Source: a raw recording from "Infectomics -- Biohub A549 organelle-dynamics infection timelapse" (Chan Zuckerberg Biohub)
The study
Live human lung adenocarcinoma A549 cells carrying fluorescent organelle reporters are imaged in 3D over time on Mantis, a combined label-free and light-sheet microscope, with or without virus. With this marker the archive has uninfected fields and fields given Zika virus at MOI 5.

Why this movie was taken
It is one of eight uninfected control fields, with no virus or vehicle added, for comparison with the Zika fields. Nobody chose it for what it shows. Top panel: G3BP1 (green), a cytosolic protein that gathers in stress granules. A viral sensor (magenta) is listed, but this well shows only background there, so its cells appear to lack it. Bottom panel: label-free phase, one plane of the same field. 100 frames, 10 min apart, from 15 to 31.5 h after the other wells were infected; 0.189 µm per pixel. The fluorescence is a projection that may not span the full cell depth, reduced in size, shown with gamma 0.7 and fixed contrast; the brightest parts can saturate. Bleaching, drift and focus are uncorrected. Fields of one well can overlap, so they are not independent replicates.

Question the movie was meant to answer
Without virus, how are G3BP1 distribution, cell shape and cell behaviour over these hours, and does anything change?

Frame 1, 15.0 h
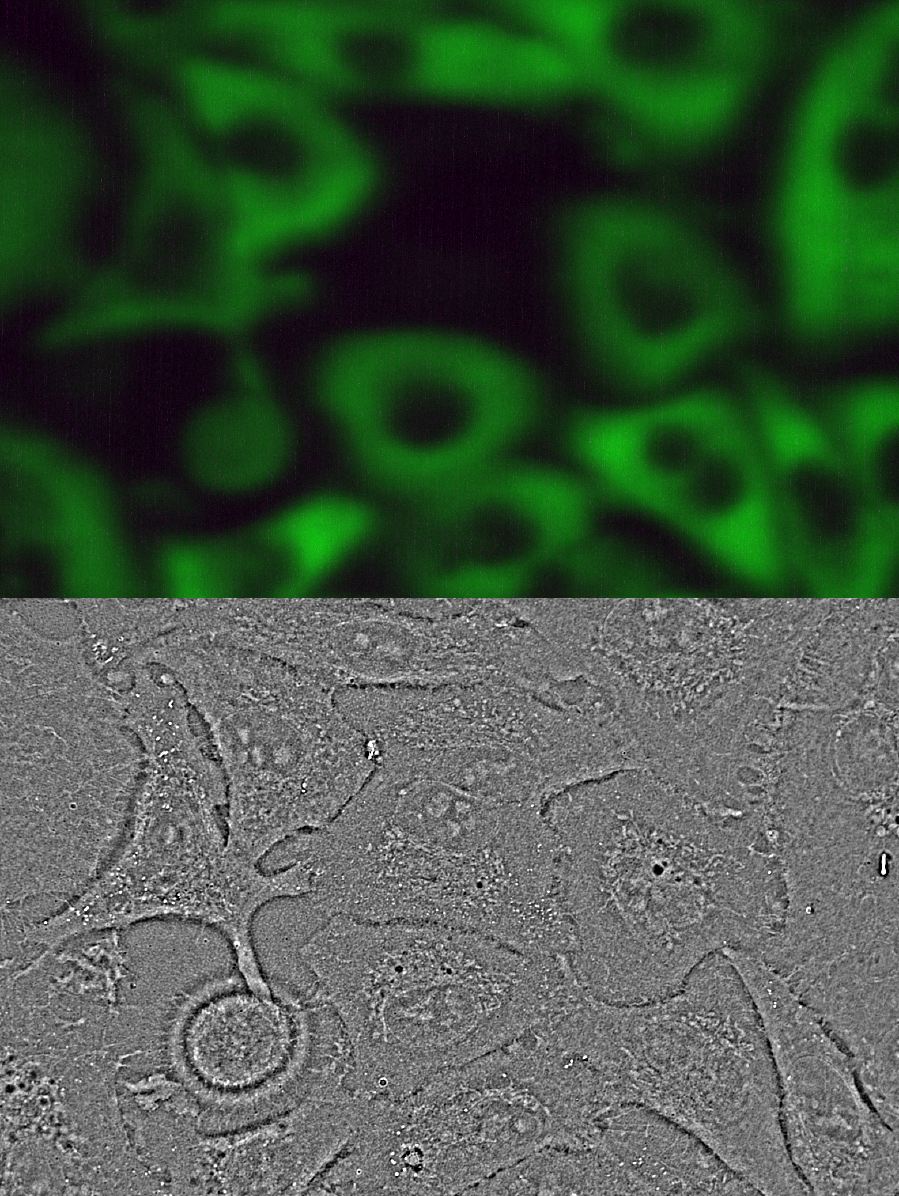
These are A549 lung carcinoma cells, an epithelial line that spreads, crawls and divides on the substrate. G3BP1 is an RNA-binding protein that normally stays dispersed in the cytosol. From other work, when stress halts translation and releases mRNA from ribosomes, G3BP1 binds that RNA and condenses with it into stress granules; Zika virus is reported to interfere with this response. These uninfected cells show what G3BP1 and the cells do without virus, including any response to culture or imaging itself.

At the start the layer looks unstressed. G3BP1 fills the cytoplasm smoothly and is largely excluded from nuclei, with no bright foci, although this blurred projection could miss small granules. Its level varies between cells: a spread cell in the centre has a nucleus and granular cytoplasm in phase but almost no G3BP1 signal, so it probably expresses little or no reporter rather than leaving a gap. One bright cell has two dark nuclear areas, so it is either binucleate or has a lobed nucleus.

Most cells are flat and closely apposed. One is rounded, touching a thin process from its neighbour, and its G3BP1 shows no nuclear void. That would fit mitosis, with the nuclear envelope gone, but a detaching or dying cell is also possible; later frames should decide.

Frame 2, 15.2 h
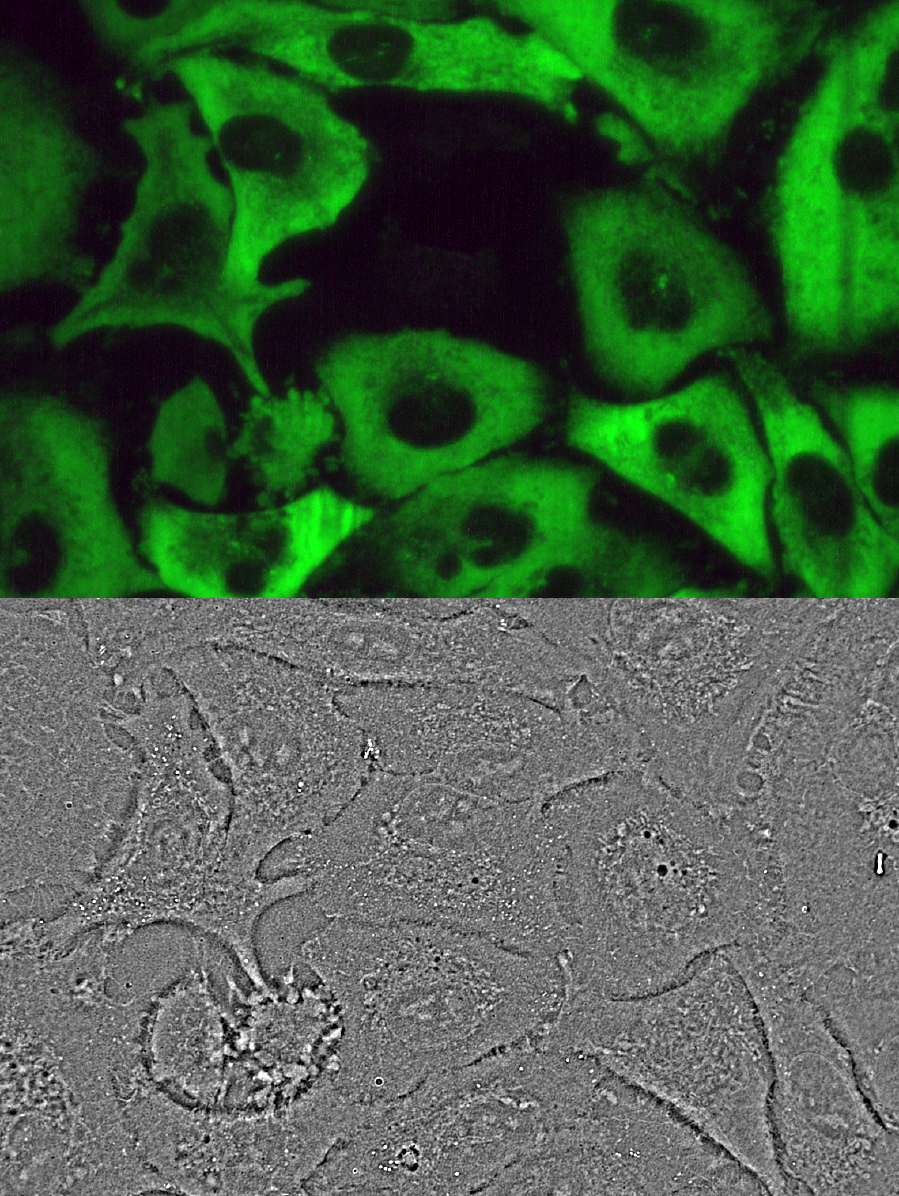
The rounded cell has most likely just divided. Within one 10-minute interval, the single sphere has become two bodies pressed together along a sharp boundary in phase, both carrying G3BP1 at similar, moderate levels. Each has a small G3BP1-poor patch near the shared side, possibly its chromosome mass. One daughter is smooth-edged while the other is covered in knobbly blebs. During cytokinesis in other cells, actomyosin contraction raises pressure and pushes blebs out where membrane separates from the cortex. Apoptosis also causes blebbing, so respreading of both daughters is the test. The neighbour's thin process still reaches the pair.

The other cells hold their shapes, and G3BP1 remains dispersed with no clear stress granules, now a stronger observation because focus is sharper; the apparent brightening therefore need not mean more G3BP1. The central cell shows a trace of signal, supporting very low expression. The possible binucleate cell now looks more like it has one lobed nucleus.

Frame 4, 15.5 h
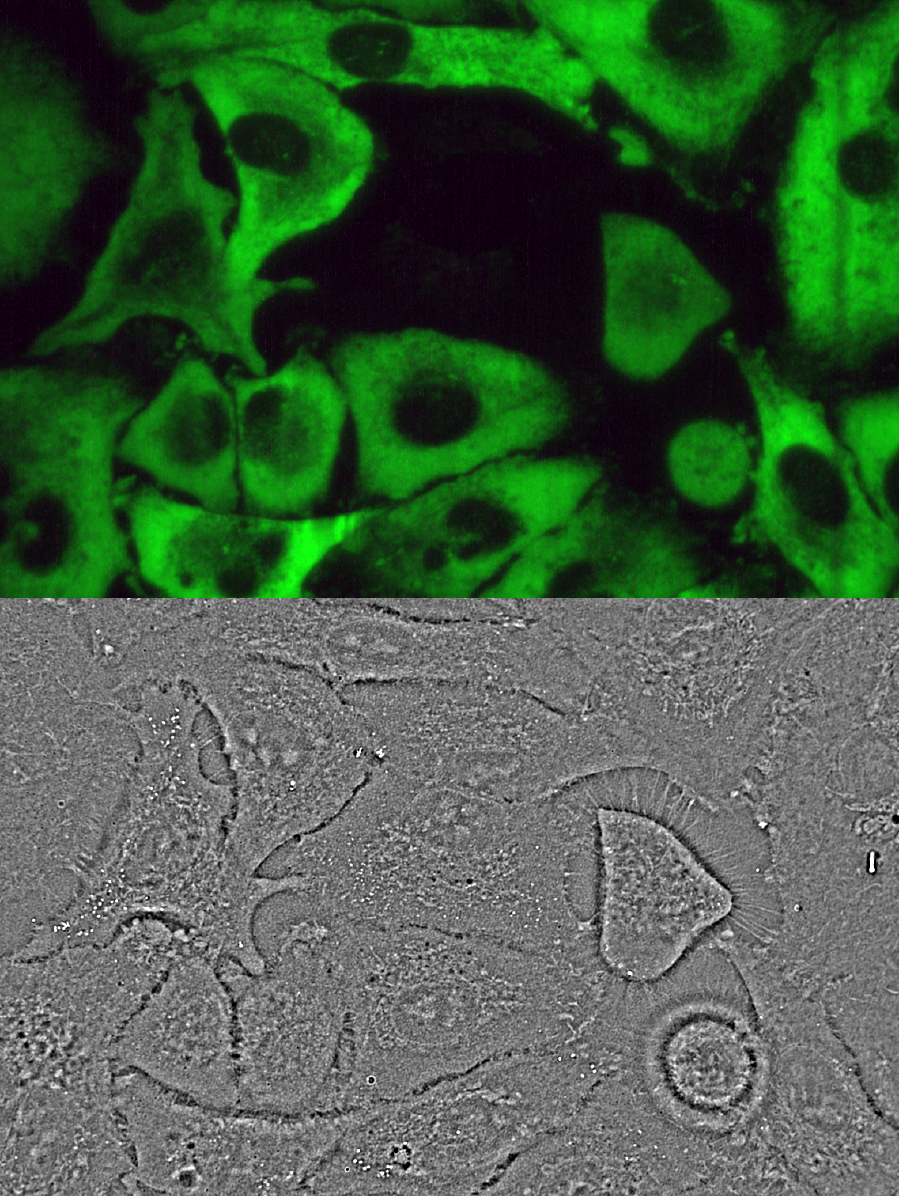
The first division has succeeded: both daughters have flattened side by side, the blebs are gone, and each has a G3BP1-poor nucleus again. G3BP1 therefore appears to be excluded as the nuclear envelopes re-form, and the blebbing fits cytokinesis rather than apoptosis.

Two more cells are now probably entering mitosis. The bright cell with a lobed nucleus pulled in within 10 minutes and then became a compact sphere. Its neighbour stayed flat with a clear nucleus until the last interval, then contracted, leaving a fan of thin retraction fibres attached to the substrate in phase. In other cells, such fibres hold the rounding cell in place and guide respreading. In both, G3BP1 now fills most of the former nuclear void, consistent with envelope breakdown, although thickening could also blur the void. Detachment or death remains possible until they divide.

A few small foci lie over the second cell's nuclear region, but no cell shows a clear stress-granule response.

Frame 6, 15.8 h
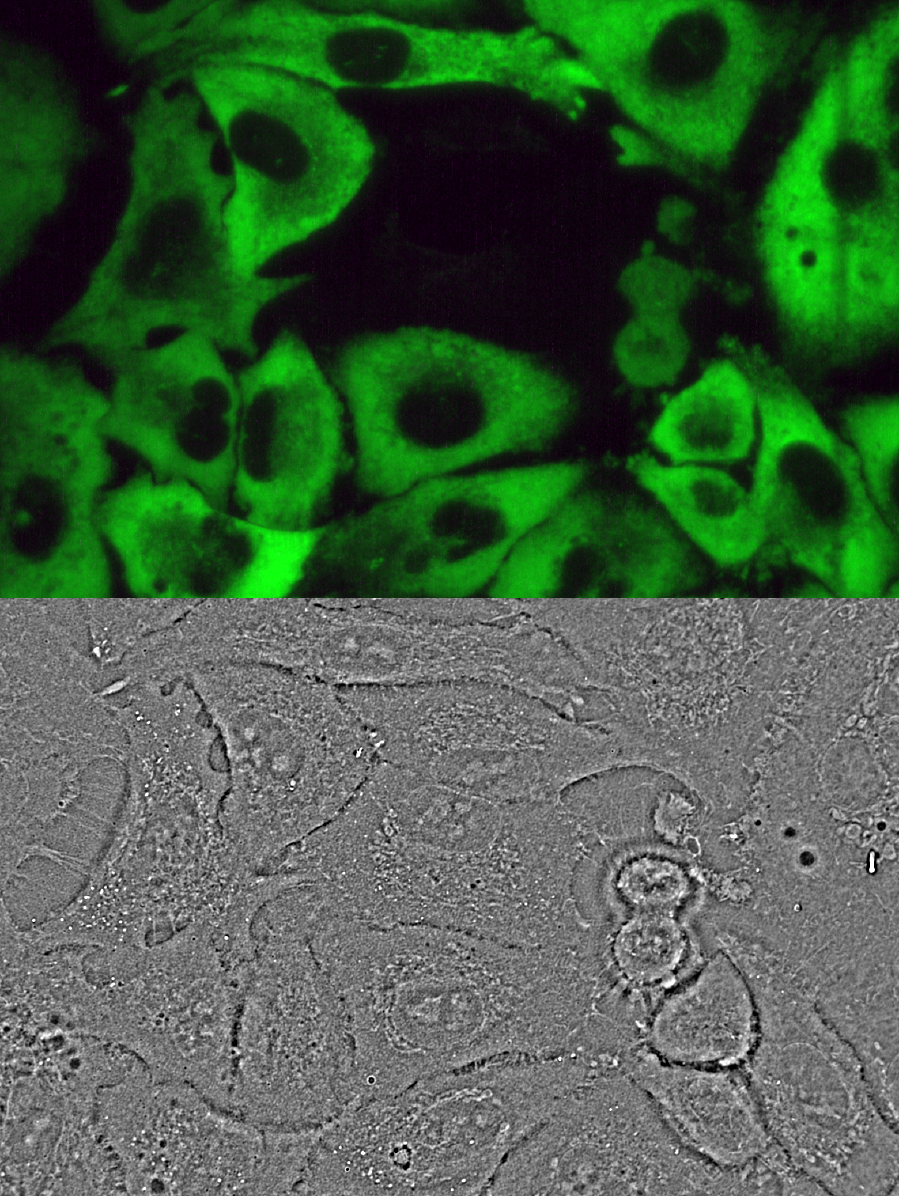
Both rounded cells were in mitosis, which settles the earlier doubt about detachment or death. The compact sphere split into two blebbing daughters within 10 minutes; in the next interval they smoothed and flattened, and G3BP1-poor nuclei reappeared, repeating the first division's sequence.

The second cell finished rounding and then showed a thin G3BP1-poor bar across its middle, probably chromosomes aligned at metaphase and excluding the protein. Ten minutes later it is a dumbbell furrowed along that plane, so anaphase and much of furrow ingression fit within one interval. Small G3BP1-containing bodies beside it may be blebs or retraction remnants.

The first daughters now have sharply dark nuclei beside their shared border, one apparently indented, consistent with completed envelope re-formation and renewed nuclear exclusion. A bright neighbour has gained two round G3BP1-free inclusions, also dark in phase, perhaps macropinosomes or other vacuoles. The second cell's faint foci have not persisted, and there is still no clear stress-granule response.

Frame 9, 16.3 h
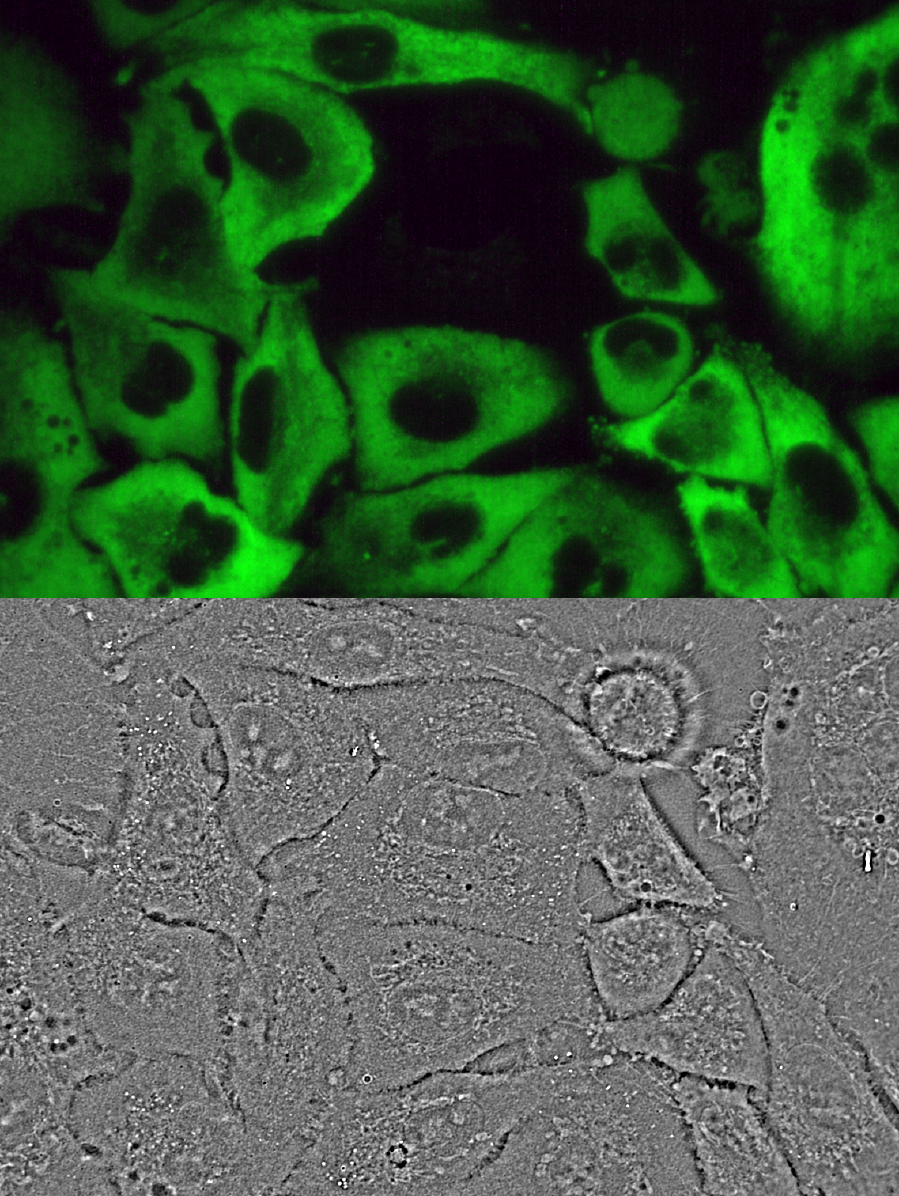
The dumbbell-shaped cell has finished dividing, and another cell has entered mitosis. Ten minutes after the furrow appeared, its daughters were separate bodies with small G3BP1-poor nuclei. These nuclei then enlarged and darkened, as expected if they swell by importing protein while G3BP1 stays in the cytoplasm. The sisters differ in pace: one has spread into an angular cell, while the other remains rounder, its crescent-shaped nucleus curving around a cytoplasmic patch, probably the centrosome and Golgi region.

The large flat cell at the right end of the long upper cell contracted within 10 minutes onto long retraction fibres, then became a sphere, still anchored by radial fibres. G3BP1 fills its former nuclear void, so envelope breakdown is likely, though it has not yet divided.

The first daughters are moving apart. The brightest neighbour threw up folded ruffles along its margin, and new G3BP1-free inclusions, dark in phase, appeared just behind them as the earlier pair faded. Dense nucleoli are bright in phase, so these are probably fluid-filled macropinosomes; other work finds macropinocytosis raised in KRAS-mutant cancer cells (PMC6265907), and A549 is a KRAS-mutant line (PMC5601710). Small G3BP1-positive bodies stay at cell margins, probably blebs or retraction remnants. Cytoplasmic G3BP1 remains dispersed, so even frequent mitosis triggers no visible stress-granule response.

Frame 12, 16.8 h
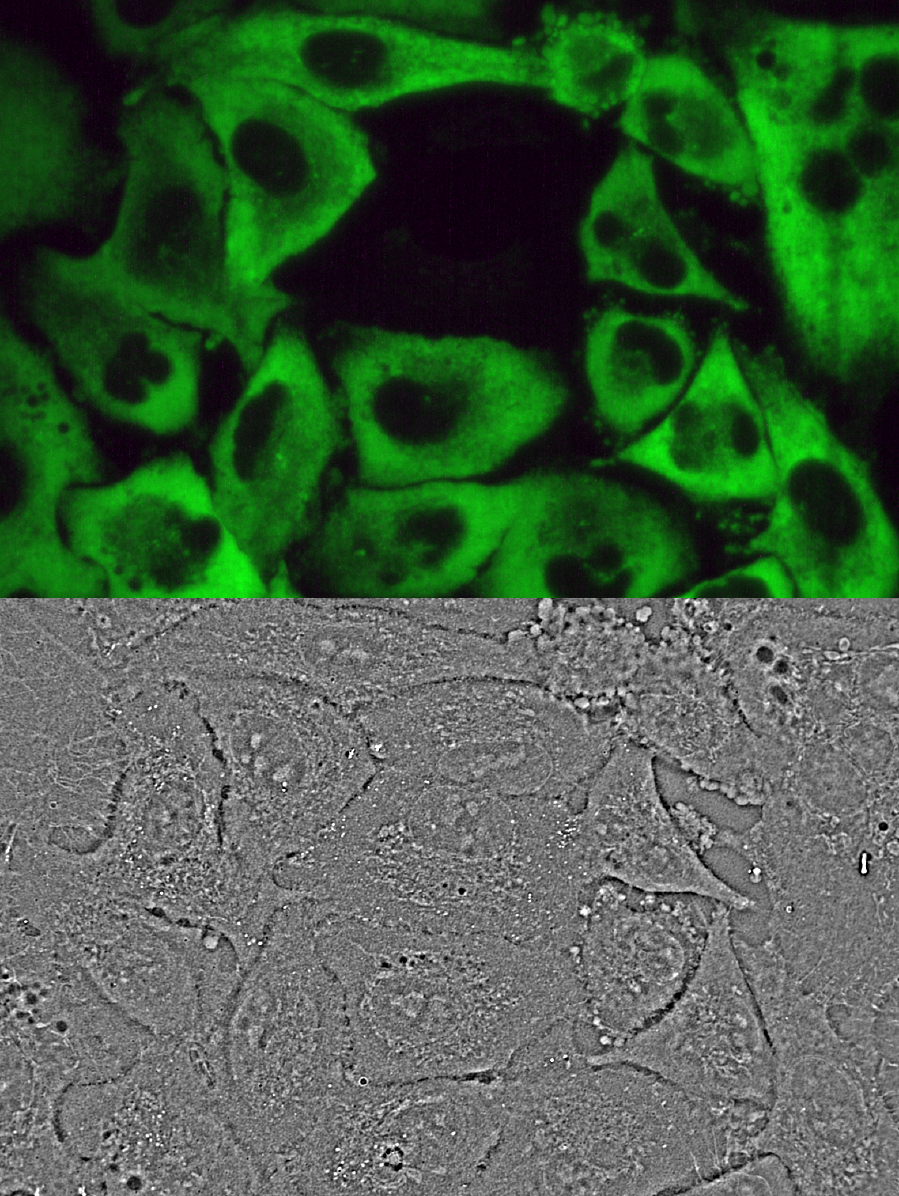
The anchored sphere has divided, confirming that it too was mitotic. By the next time point it was two heavily blebbing bodies, so anaphase and furrowing took no more than about 10 minutes. The sisters then recovered at different rates: one lost most of its blebs, flattened beside the large bright cell and regained a curved G3BP1-poor nucleus, while the other is still rounded and blebbed, its nuclear exclusion only beginning to show. Slower cortical relaxation or weaker adhesion could explain the lag.

The large bright cell at the right is multinucleate: several separate G3BP1-poor nuclei lie in one continuous cytoplasm, each outlined in phase, probably after a failed cytokinesis or a fusion before the movie began. It sits beside these divisions without rounding itself.

Older daughters continue to spread and separate. One of the compact sphere's daughters has largely left the field, with small G3BP1-positive bodies where it had been, probably shed blebs or retraction remnants. The other, and the angular daughter, each show two dark nuclear areas, from a lobed nucleus or two nuclei; this projection cannot distinguish them.

A tiny G3BP1 focus persists between those areas in the angular cell, but remains isolated. Elsewhere G3BP1 stays dispersed, with no evident stress-granule response.

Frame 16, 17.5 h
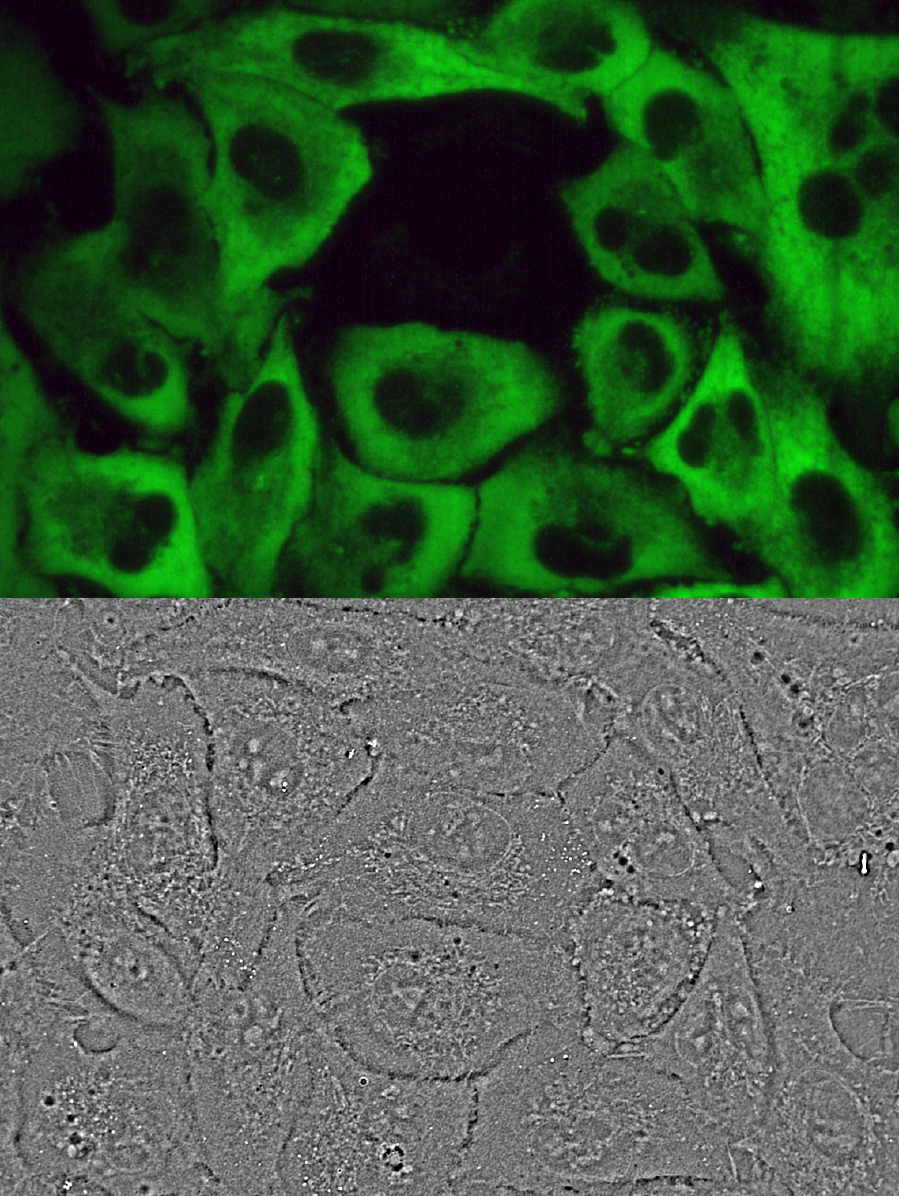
The slow sister from the last division was only delayed. It regained a G3BP1-poor nucleus within about 10 minutes, lost most of its blebs over the next 20 to 30, and is now a flat, smooth cell. Its sister's curved nucleus has become rounder and darker, fitting continued post-mitotic nuclear growth. The crescent-nucleus daughter is now the slowest, with knobbly edges well over an hour after dividing; weak adhesion or persistent cortical contractility could explain this. Nearby daughters have spread to nearly close the gaps between them. No cell newly entered mitosis, so the earlier run of divisions has paused.

The narrowing spindle-shaped cell in the left half keeps a faint cluster of puncta beside its nucleus, possibly in the centrosome-Golgi region. Its cytoplasm stays diffuse, so this is not a clear stress-granule response.

Phase shows two nuclei in the central G3BP1-poor territory, so the earlier "single cell" is probably two low-expressing neighbours, or one binucleate cell.

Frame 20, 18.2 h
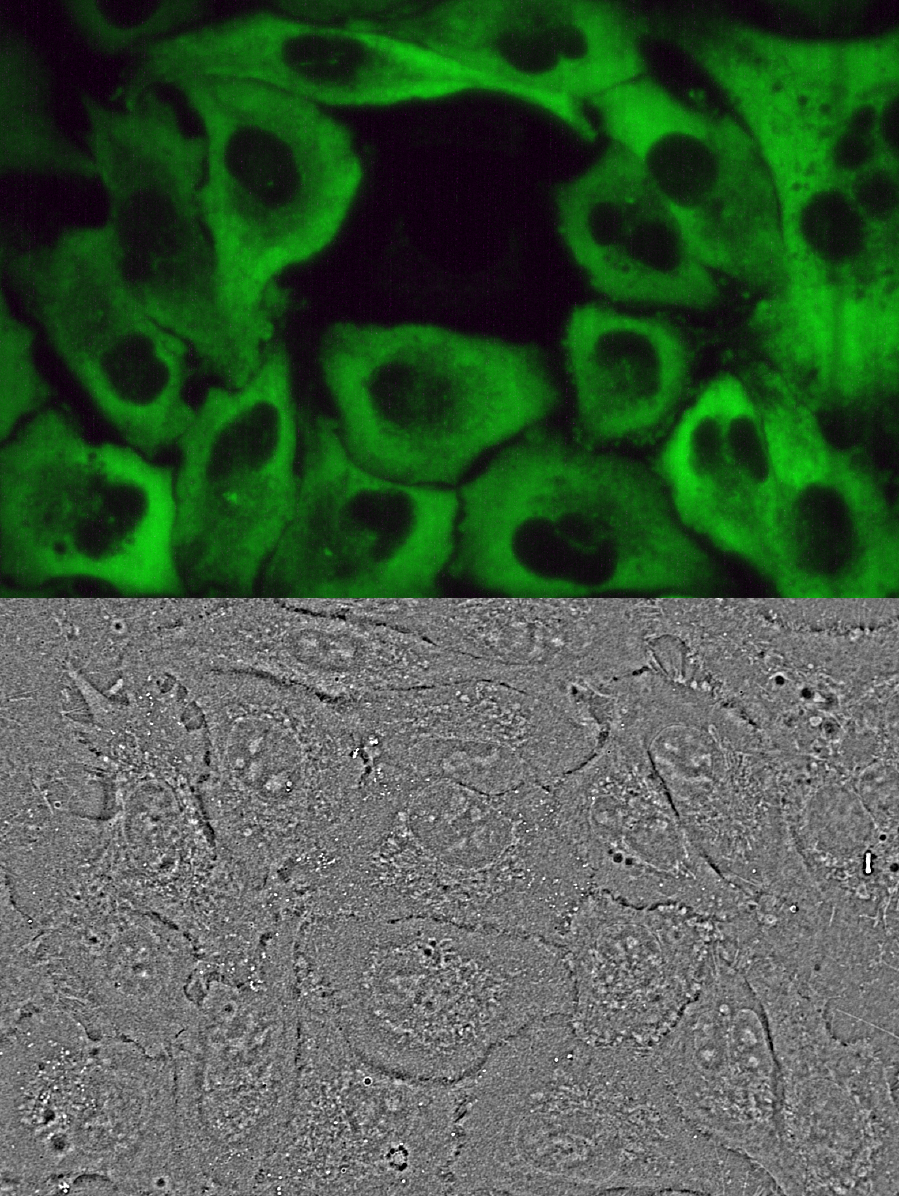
The recently divided cells are now in interphase spreading and migration, and no cell enters mitosis, so the pause in divisions continues. The crescent-nucleus daughter has largely lost its knobbly contour and become squarer, with small bodies still along its edge. This fits delayed cortical relaxation and firmer adhesion rather than death. Its nucleus still curves around a G3BP1-containing patch.

Other cells remodel their edges. The bright triangular daughter kept its pointed tip until 18.0 h, then withdrew it to a blunt end within 10 minutes, probably by releasing adhesion there. A neighbour meanwhile spread into much of the gap beside the angular daughter. The spindle-shaped cell has shortened its tip and broadened, reversing its earlier narrowing.

Phase hints at a border between the central low-expressing nuclei, favouring two cells over one binucleate cell. The angular daughter's focus and the spindle cell's perinuclear puncta persist, but remain sparse within dispersed G3BP1, so there is still no evident stress-granule response.

